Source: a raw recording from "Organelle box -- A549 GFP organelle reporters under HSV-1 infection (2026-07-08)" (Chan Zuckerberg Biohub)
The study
Live human A549 lung adenocarcinoma cells, each well carrying one GFP-tagged organelle marker, were left uninfected or given mCherry-tagged herpes simplex virus 1 (HSV-1) at MOI 3, and imaged on a spinning-disk confocal every 3 h.

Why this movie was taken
It is one field of an infected well (B4) in a collection made to record organelles, cell form and nuclei with and without virus. For this marker there are 32 infected and 18 uninfected fields; nobody chose this one for what it shows. Top left: GFP-PEX3 (peroxisomes), maximum projection that may not span the whole cell depth. Top right: label-free phase, reconstructed from brightfield, one plane. Bottom left: viral mCherry, which fills infected cells, one plane. Bottom right: Hoechst (DNA), one plane. Seven frames at 0, 3, 6, 9, 12, 15 and 18 h after virus was added; 0.351 µm per pixel. Contrast is fixed, fluorescence gamma 0.7; the brightest parts can saturate. No correction for bleaching, drift or focus. Cells can move, divide or detach unseen between frames, and single planes miss what lies out of focus.

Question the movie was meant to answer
Do the peroxisome signal, cell shape, nuclei and viral mCherry change over 18 h after virus is added, and if so when and in which cells?

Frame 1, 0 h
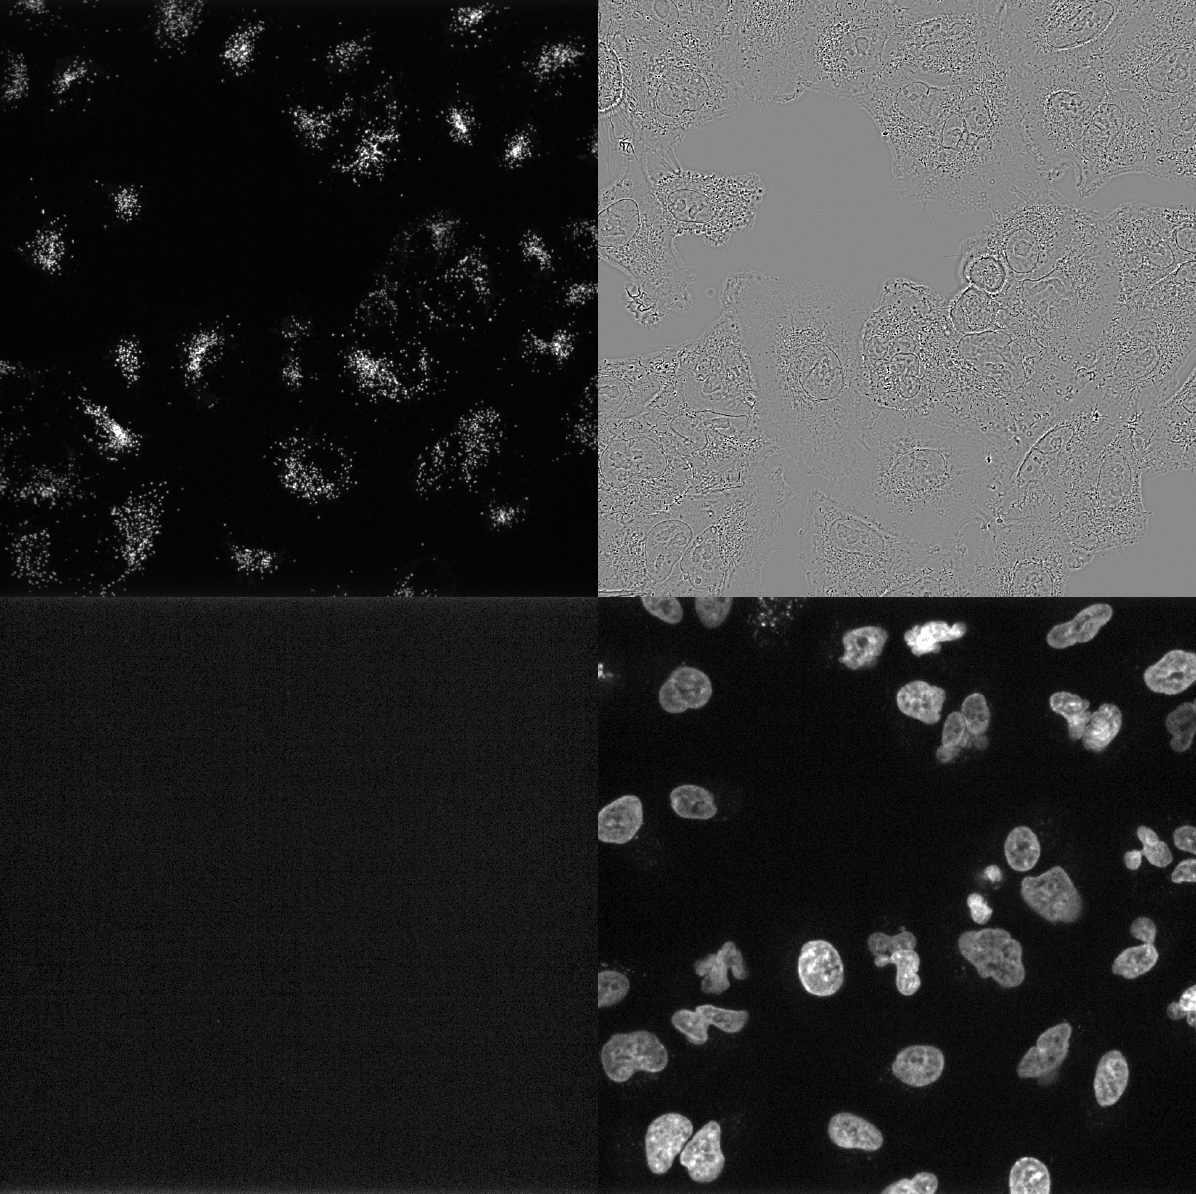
A549 cells are flat lung epithelial cells whose peroxisomes break down very-long-chain fatty acids, help make plasmalogens and carry some of the antiviral adaptor MAVS. PEX3, the GFP-tagged marker, sits in the peroxisome membrane and receives newly made membrane proteins from PEX19. HSV-1 delivers its DNA to the nucleus, where viral genes are expressed in waves and the genome is copied. In other work this compacts host chromatin toward the nuclear rim [PMC6832731], rounds the cell and raises peroxisome numbers [PMC9366835]. The experiment asks whether such changes occur here, and in which cells.

At 0 h the virus has been added but no cell shows mCherry above background, as expected before viral genes have had time to make protein. Peroxisomes are discrete puncta, densest beside the nucleus and sparser toward the periphery; their abundance and spread already differ between cells. Most cells are spread in a patchy sheet with open gaps. Many nuclei are already lobed or apparently segmented, so irregular shape alone cannot later be credited to infection. Two touching rounded cells at the edge of the central group each hold one small, bright, compact DNA mass. They look like the daughters of a division just finishing, with chromosomes still condensed, though dying cells cannot be excluded from one frame.

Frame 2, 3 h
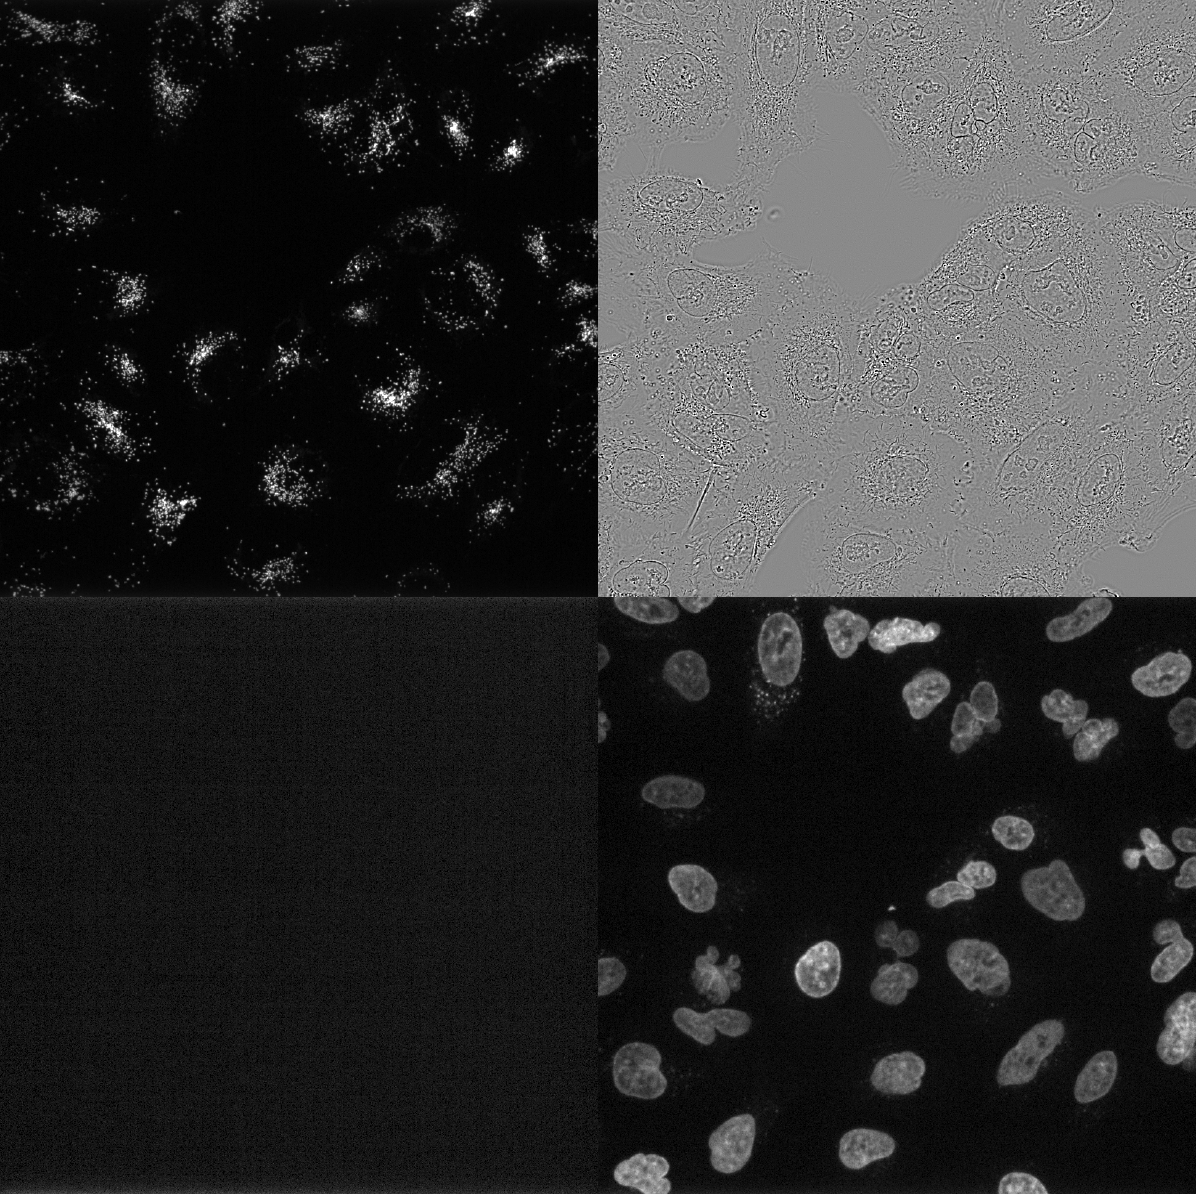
The cells are still behaving as a healthy, motile epithelium, with no visible sign of infection. No cell shows mCherry above background; viral entry and early gene expression may be under way, but reporter protein has not built up to a detectable level.

The two rounded cells have completed a division: where their compact DNA lay, two neighbouring interphase-like nuclei sit in flattened cells, each with a small peroxisome cluster. They have decondensed their chromosomes and respread.

Neighbouring cells have spread and migrated into the open gap, narrowing it. Several nuclei look smoother and broader, probably because their cells flattened, although lobed nuclei persist and a single plane can change their outline. Chromatin has not collected at the nuclear rim. Peroxisomes remain discrete and mostly beside nuclei; their clusters shift with their cells, with no consistent change in abundance.

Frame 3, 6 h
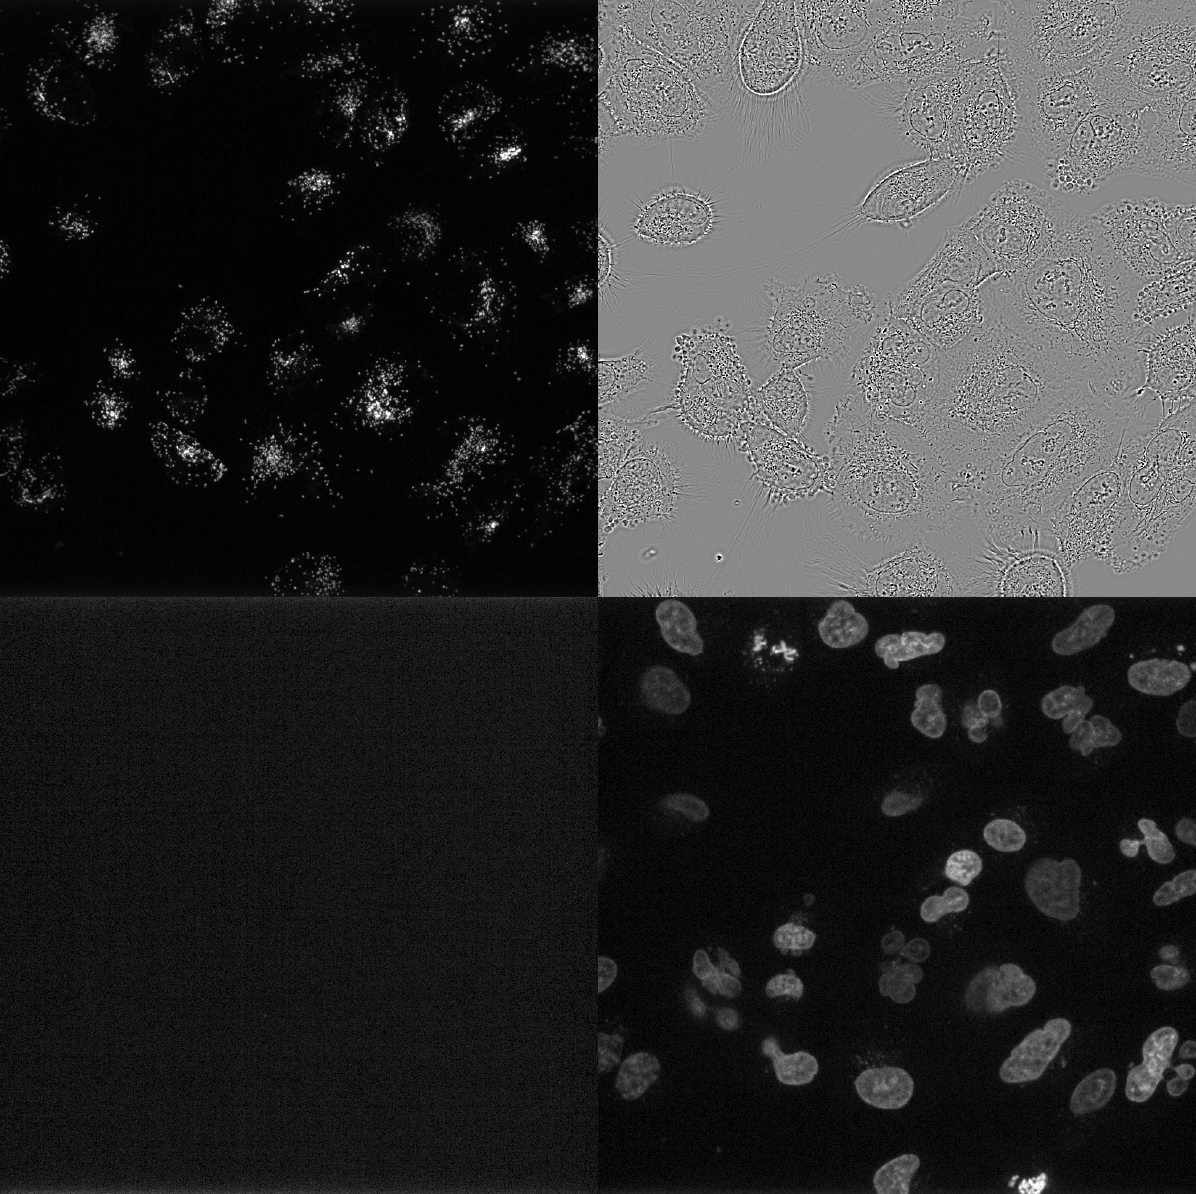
Several cells have lost their spread form and pulled back from their neighbours, reopening the gap that was closing at 3 h. The isolated cell beside it is now a compact oval with fine retraction fibres marking its former footprint, and a group below has contracted and grown knobbly edges. The oval cell's DNA is not condensed, so mitotic rounding does not explain it. Weakened adhesion and increased actomyosin contraction are likely. No mCherry is detectable in any cell, but uninfected wells imaged the same way keep spreading through 6 h, so imaging stress alone is an unlikely cause. Early infection is the better explanation: in fibroblasts the viral vhs protein lowers expression of integrin adhesion genes within 8 h [PMC7925104]. An effect of the inoculum itself is not excluded.

Division continues. Two other rounded cells contain bright, condensed DNA, probably chromosomes in early mitosis. A large, bright nucleus has apparently been replaced by two small facing nuclei in adjoining cells, probably daughters, each with some peroxisomes.

Peroxisomes stay punctate and draw closer together in some contracted cells. PEX3 signal per nucleus is nonetheless about a quarter below 0 h, whereas it is nearly unchanged in uninfected wells. Nuclear Hoechst has also dimmed faster than there, to under half, but interphase chromatin shows no consistent collection at the rim.

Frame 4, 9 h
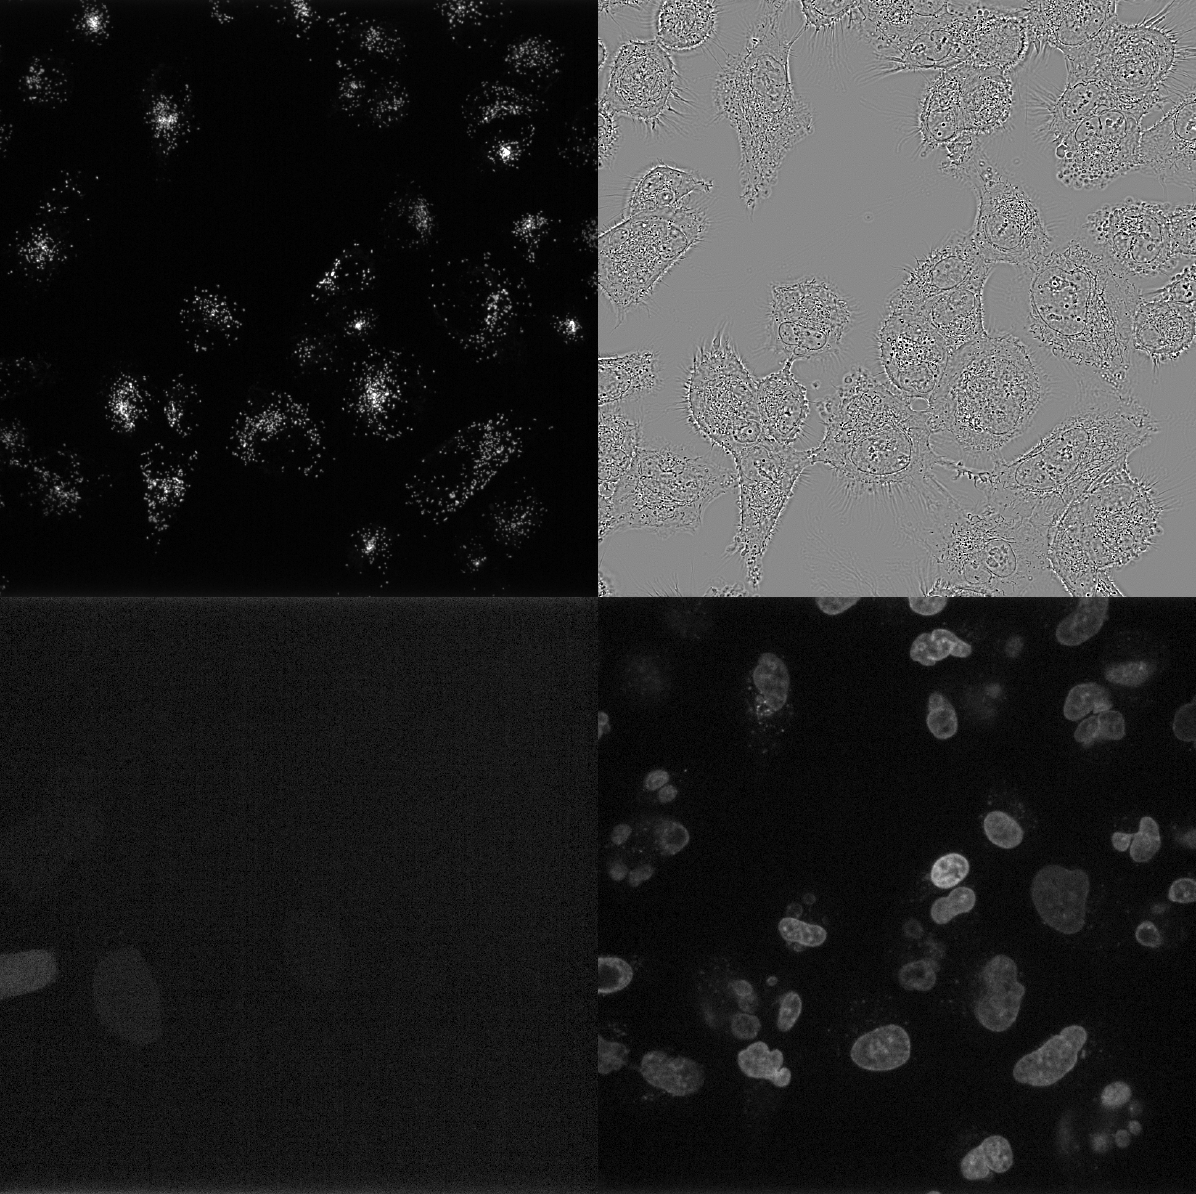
Viral genes are now being expressed: mCherry rises above background for the first time, between 6 and 9 h, clearly in two cells and barely in at least two more. The brightest lies at the left edge of the field, and the next belongs to the knobbly, contracted group seen at 6 h. The faintest are elongated cells at the left of the field and one rounded member of the central group. The reporter's appearance in a contracted cell makes infection a stronger explanation for the shape change. Many cells without detectable mCherry are also retracting, but cells in uninfected wells stay spread at this time, so these may be infected ahead of their reporter. The staggered onset probably reflects differences in viral dose and entry time.

The sheet is opening further as cells narrow, bristle with retraction fibres and separate. The edge reporter cell's nucleus has a brighter rim and darker interior, suggestive of viral chromatin displacement, but similar nuclei occur in cells without clear mCherry.

Peroxisomes remain punctate. They have gathered into one cluster in the dimmer of the two clear reporter cells and are sparse in the edge cell, so their arrangement shows no shared response. Across the field, PEX3 signal per nucleus is down by about a third, a fall not matched in uninfected wells.

The upper mitotic cell has probably exited division: an elongated, spread cell with a decondensed nucleus now occupies its place.

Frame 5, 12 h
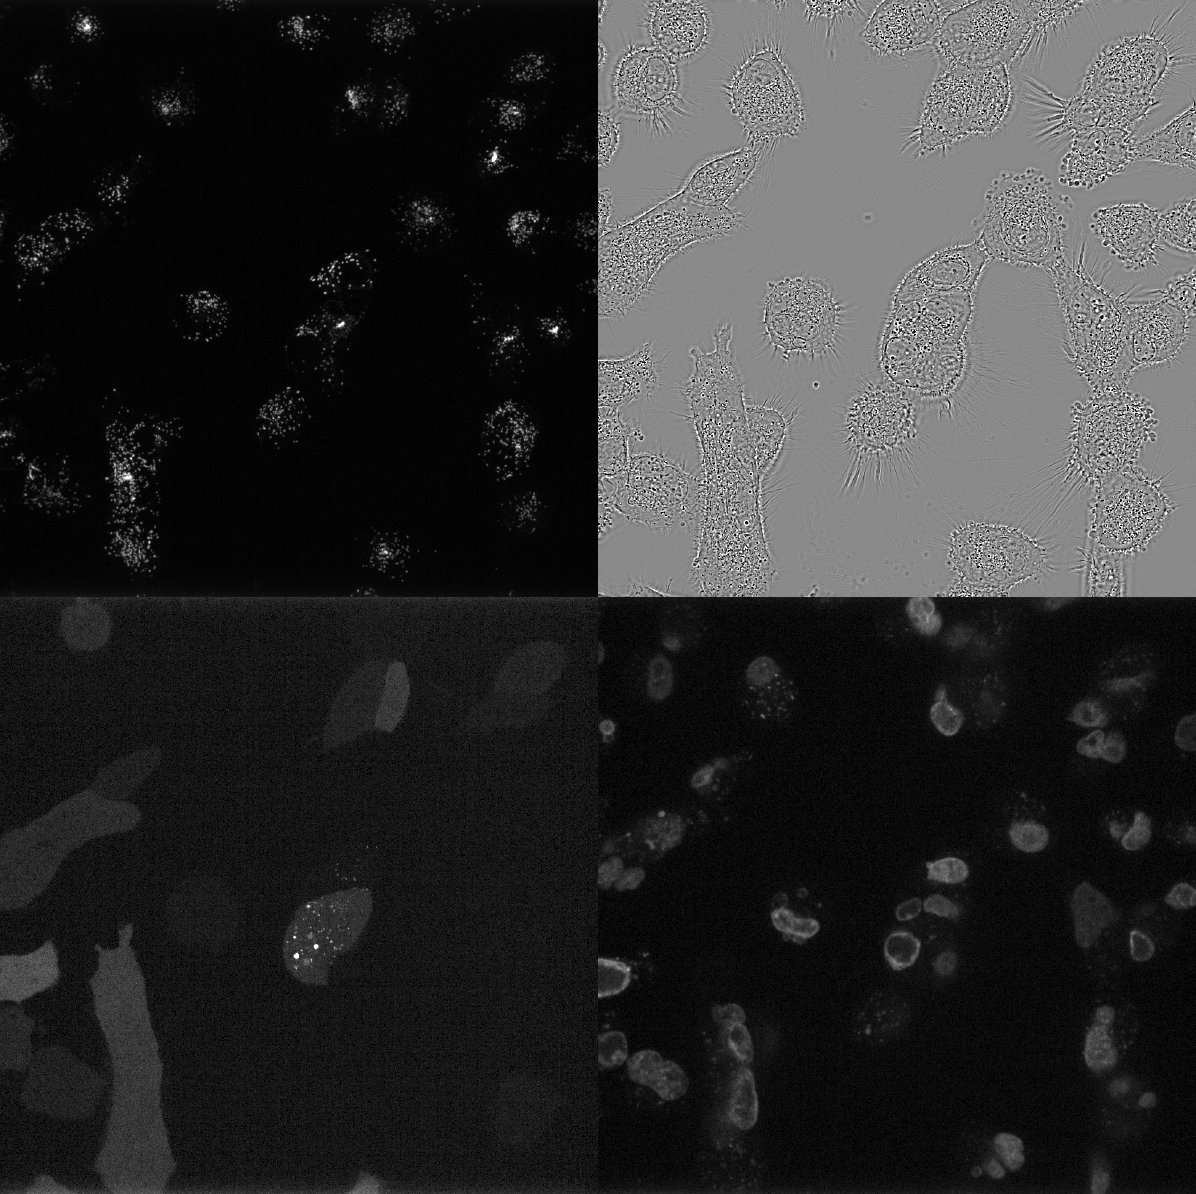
Viral gene expression is now detectable in many more cells: mCherry has risen from four or so cells to about seventeen, some only partly in the field, at very unequal levels. This probably reflects cells infected at first exposure reaching detectable expression at different times, although spread between neighbours is possible.

In the central group, the round cell barely positive at 9 h is now clearly positive with bright mCherry puncta, and contains a nucleus whose DNA forms a thin rim around a dark interior. Growing viral replication compartments probably pushed the chromatin outward. Its mCherry also fills the place of the adjoining, previously negative cell without a clear step, so these two may have fused. A similar ring nucleus lies in a cell to the right without clear mCherry, so the reporter may lag or miss infected cells.

The dimmer clear reporter cell from 9 h and its lower neighbour now form one long column with even mCherry, several nuclei and peroxisomes throughout. Fusion by viral glycoproteins is likely, but tight overlap is not excluded.

Other cells round up on retraction fibres, and a large central cell has gone from its place, having detached, migrated or contracted against a neighbour. Peroxisomes compact in rounded cells and spread along the column. PEX3 signal per nucleus is now about half its starting level, against four-fifths or more in uninfected wells. Rounded cells may exceed the projected depth, which would exaggerate the loss.

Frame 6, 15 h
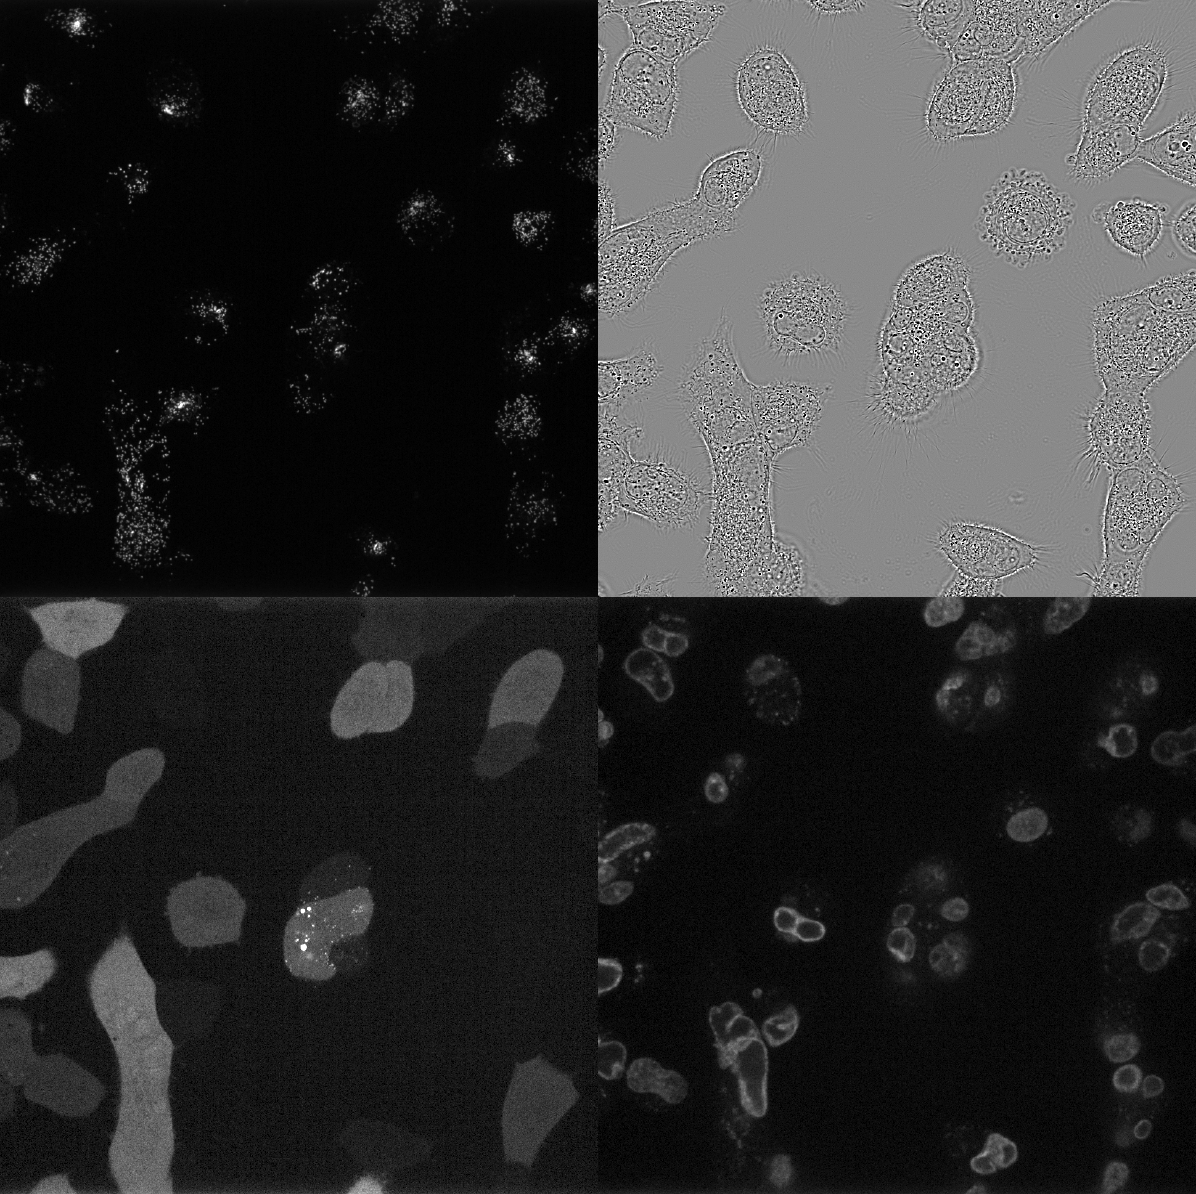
Viral gene expression is now advancing in most infected cells: mCherry has brightened strongly in cells already positive and appeared in others. The isolated cell left of the central group, barely detectable at 12 h, is clearly positive, and its lobed nucleus now appears as two adjoining rings. Similar rims around dark interiors are more widespread, consistent with growing replication compartments displacing chromatin, though some occur in cells without clear mCherry.

The long column has brightened evenly and several nuclei crowd its upper part, strengthening the case for fusion. The upper pair, unequal at 12 h, now nearly matches in mCherry; cytoplasmic mixing is possible, but a faint seam remains and both could have risen independently. In the central group, sharp steps in mCherry separate the bright part from dimmer cells above and below, which argues against mixing of the whole group.

Retraction is not uniform: the column's right neighbour has spread, while a reporter-negative cell right of centre is round and separated, with an evenly filled nucleus. Peroxisomes remain punctate. PEX3 signal per nucleus stays at about half its starting level, and it has fallen in the reporter-negative round cell as well as in the isolated positive one, so the loss is not confined to reporter-positive cells.

